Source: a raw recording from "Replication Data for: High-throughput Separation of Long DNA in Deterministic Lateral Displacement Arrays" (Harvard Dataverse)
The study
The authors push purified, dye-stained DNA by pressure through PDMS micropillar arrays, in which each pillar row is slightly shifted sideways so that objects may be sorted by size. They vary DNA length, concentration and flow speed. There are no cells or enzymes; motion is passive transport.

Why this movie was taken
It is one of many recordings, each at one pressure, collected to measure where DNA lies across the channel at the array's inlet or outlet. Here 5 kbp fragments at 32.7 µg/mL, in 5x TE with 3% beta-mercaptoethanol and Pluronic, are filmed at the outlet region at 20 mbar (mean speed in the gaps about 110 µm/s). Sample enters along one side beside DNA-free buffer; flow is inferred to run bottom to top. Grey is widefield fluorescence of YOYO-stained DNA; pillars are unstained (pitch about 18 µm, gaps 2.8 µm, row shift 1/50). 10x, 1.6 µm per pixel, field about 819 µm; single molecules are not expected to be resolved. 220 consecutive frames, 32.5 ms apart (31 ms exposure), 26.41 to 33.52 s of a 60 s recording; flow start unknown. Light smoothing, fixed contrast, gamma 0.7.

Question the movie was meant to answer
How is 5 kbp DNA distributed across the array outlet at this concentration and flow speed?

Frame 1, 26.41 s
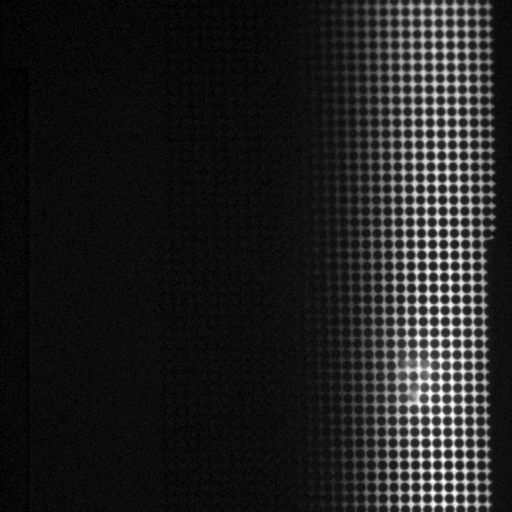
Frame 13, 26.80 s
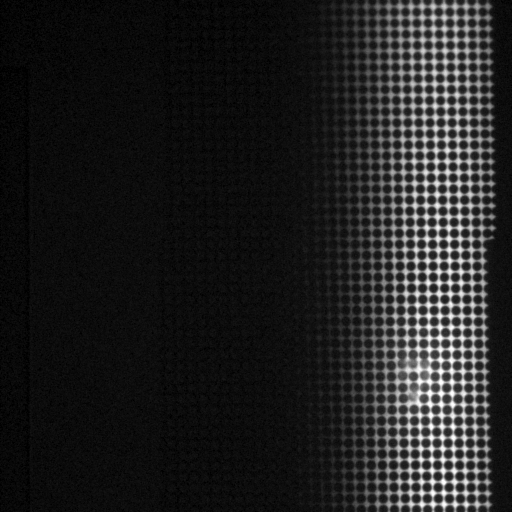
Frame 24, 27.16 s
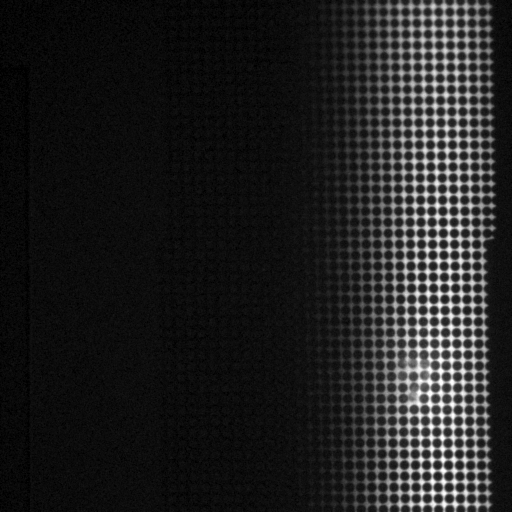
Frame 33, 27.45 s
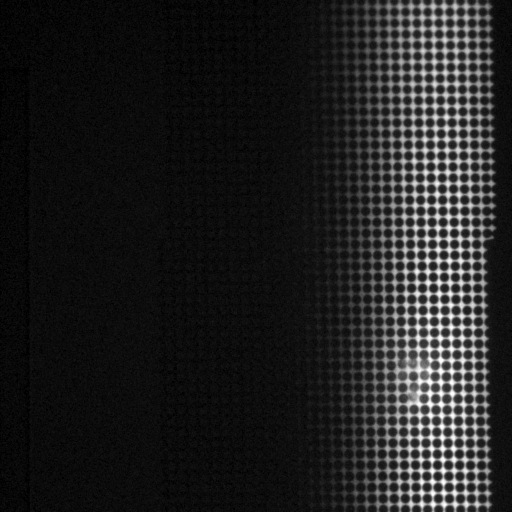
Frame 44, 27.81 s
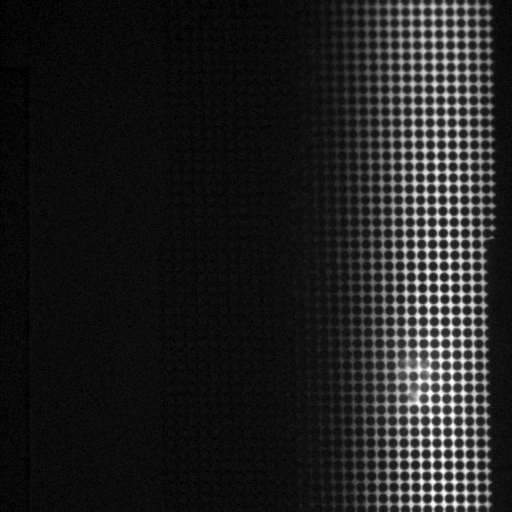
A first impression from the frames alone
The shallow wall dip and the ~100 µm wider stream do not fit one uniform sideways displacement. Frames and notes: the wall-side column keeps about 60% of peak signal, the peak lies some 80 µm from the wall, and the edge falls from 90% to 10% over about 125 µm. From the notes' other recordings, the half-height edge is about 100 µm farther from the wall than at 500 mbar. Inference: if the edge is an initially sharp front blurred by diffusion, its standard deviation is about 49 µm, so D times t is about 1200 µm². DNA cannot cross the wall, so a steady drift v should give a fractional gradient v/D beside it. A 100 µm shift would make v/D about 0.08 per µm, nearly emptying the first columns. The measured dip averages only about 0.006 per µm, enough for a shift of roughly 10 µm (perhaps 20 if the slope steepens at the wall). This comparison does not depend on the assumed diffusion coefficient or array length. Either most of the extra width was present at the inlet (a different sample/buffer split), or coils are returned to the wall, for example at the periodic wall steps, or displacement varies across the array. This weakens the notes' reading that partial bumping shifted the whole stream.

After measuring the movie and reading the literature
One weak sideways push explains the DNA stream
The shallow dim strip beside the wall and the wider DNA stream can both be reproduced by one small steady sideways shift of about 50 µm plus spreading, so the claimed conflict disappears, although the paper says that this short DNA is not displaced at all.

Three things could not be tested: the inlet profile, the constancy of the lamp, and bumping of single coils. The strictest joint test, one lamp scale and one inlet width for all four low-concentration movies, failed (2.4-9.5% rms). At least one of those two things changed between recordings.

In this array the pillar columns lean away from the sample-side wall, which steps back by one lane each period. DNA pushed along the columns should leave the wall depleted. The reader found a shallow wall dip and a stream edge about 100 µm farther out than at 500 mbar, and argued that one uniform displacement cannot make both.

The measurements hold. At 20 mbar the wall lane has 0.53-0.59 of peak signal and the peak lies 80 µm from the wall; the half-height edge lies 92 µm beyond that at 500 mbar, steady to under 1 µm per frame. The dip is clear in 3 of 3 low-concentration movies at 10-50 mbar. At 500 mbar, in the same lane and optics, wall signal is 0.98 of peak.

The argument does not hold. It equates the movement of the half-height edge with the drift. Spreading lowers the peak of a narrow stream, and half of a lower peak lies farther out. It also takes Dt near 1200 µm² from the edge, where fitting needs 2000-2500. A drift-diffusion model with a reflecting wall, started from the 68 µm stream of 500 mbar, fits 20 mbar to 1% with one shift of 48-54 µm and predicts dip, peak and edge together. Shifts of 30-60 fit nearly as well. No drift fails, and so does 100 µm. All 3 of the 10-50 mbar movies are fitted to 0.8-1.4%. This shows that uniform drift is sufficient, not that displacement is uniform.

An inlet change probably contributes. If the lamp was constant, total signal is 1.20-1.28 times that at 500 mbar in this movie and 1.44 times at 50. An undiluted wide stream would need about 2.2, and could not make the dip. Dimming after the wall step is as strong at 500 mbar, so re-entry is not needed, though it was not simulated.

The source paper says that 5 kbp DNA is 'not at all displaced' and plots the distributions in Figure 3A, not viewable here. The fits suggest about 10% of full displacement at 20-50 mbar and little at 500. Theory for subcritical particles predicts a shift that vanishes at high speed (PMC12177873), and uniform drift plus dispersion is the known description (PMC7559514). What is left as new is one DNA case, from one movie per pressure. The mechanism is inferred, and spreading that hardly depends on flow speed remains unexplained.

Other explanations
(1) Most extra width came from the inlet split: about 15%. FOR: total signal 1.20-1.28 (20 mbar) and 1.44 (50) times that at 500; the common-lamp, common-width joint fit fails; pressure offsets matter more at low pressure. AGAINST: the peak is diluted to about 0.57 at 20 mbar; a wide slab without drift cannot make the dip; a w of 140 µm with a 20 µm shift fits worse, 1.5-2.0% against 0.8-1.0%. A partial inlet contribution is likely.
(2) Return of DNA to the wall at the steps, or spatially varying displacement: about 10% as a needed ingredient. FOR: the first three nodes after the step are dim. AGAINST: they are as dim at 500 mbar (0.23-0.41 of lane 3), which suggests local geometry. Re-entry was not simulated, so it is unnecessary rather than excluded.
(3) Optical or wall-geometry artefact, or glow filling an empty lane: under 3%. The same lane reaches 0.98 of peak at 500 mbar; signal beyond the wall falls to background in a few pixels. No point-spread model was fitted.
(4) Fixed fluid leakage along the wall: about 2%; it should act at 500 mbar too.

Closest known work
PMC12177873 (opened), nearest: advection-diffusion theory of DLD; the migration angle of subcritical particles rises with Péclet number to a maximum, then falls to zero. Same: a small shift at 10-50 mbar that is nearly gone at 500. Differs: rigid spheres, 14° lattice, simulation, no wall dip, no DNA. Left as new: only the experimental case of 5 kbp DNA in a 1/50 array, read through a wall dip.
PMC7559514 (opened): large-scale DLD transport as constant mean drift plus effective dispersion, exit position depending continuously on size. Same: the model used here. Differs: rigid particles, narrow injection, no wall profile.
PMC9611613 (source, opened): same data, states no displacement of 5 kbp.
PMC11506467 (opened by keyword only, no match; abstract): boundary correction of DLD for cells.
Heller and Bruus 2008 (source reference 34, not opened): diffusion in DLD.

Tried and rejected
First photon scale from all bright pixels suggested conserved total DNA (0.81-1.0 of 500 mbar, full slope); rejected because node noise is temporally correlated (lag-1 0.48 at 20 mbar nodes, 0.04 at 500) and the slope depends on lag and band. Pillar-centre pixels are cleaner but not white (lag-1 0.31 at 20 mbar). They give 0.99-1.13 (10 mbar), 1.20-1.28 (20), 1.44 (50), so total DNA is not conserved at 50 mbar if the lamp was constant.
Joint fit with one lamp scale and one inlet width failed with the pillar scale (w 28-30, rms 2.4-9.5%); with the biased scale its overall rms was 2.3-3.4%.
Bright patch near (415, 390) fills with sample and goes dark at 500 mbar, so it is no lamp standard. Degenerate or failed fits were not used: 500 mbar mid with w fixed (shift -411), w of 3-8 µm at 10 mbar and high concentration, one solver crash. 
ARTEFACT CHECKS. Averaging: stream position varies by at most 0.8 µm sd per frame, so meander cannot make the blur. Excerpt: the three thirds of the excerpt agree to 1 µm at 20 mbar; the rest of the 60 s recording was not seen. Display: a wrong gamma changes the dip (0.59 to 0.45 in the extreme) and Dt (1540-2490), but not the 20 mbar shift of 47-48 µm or the failure without drift. Widefield projection through depth cannot be undone, but the 500 mbar control passes the same optics.

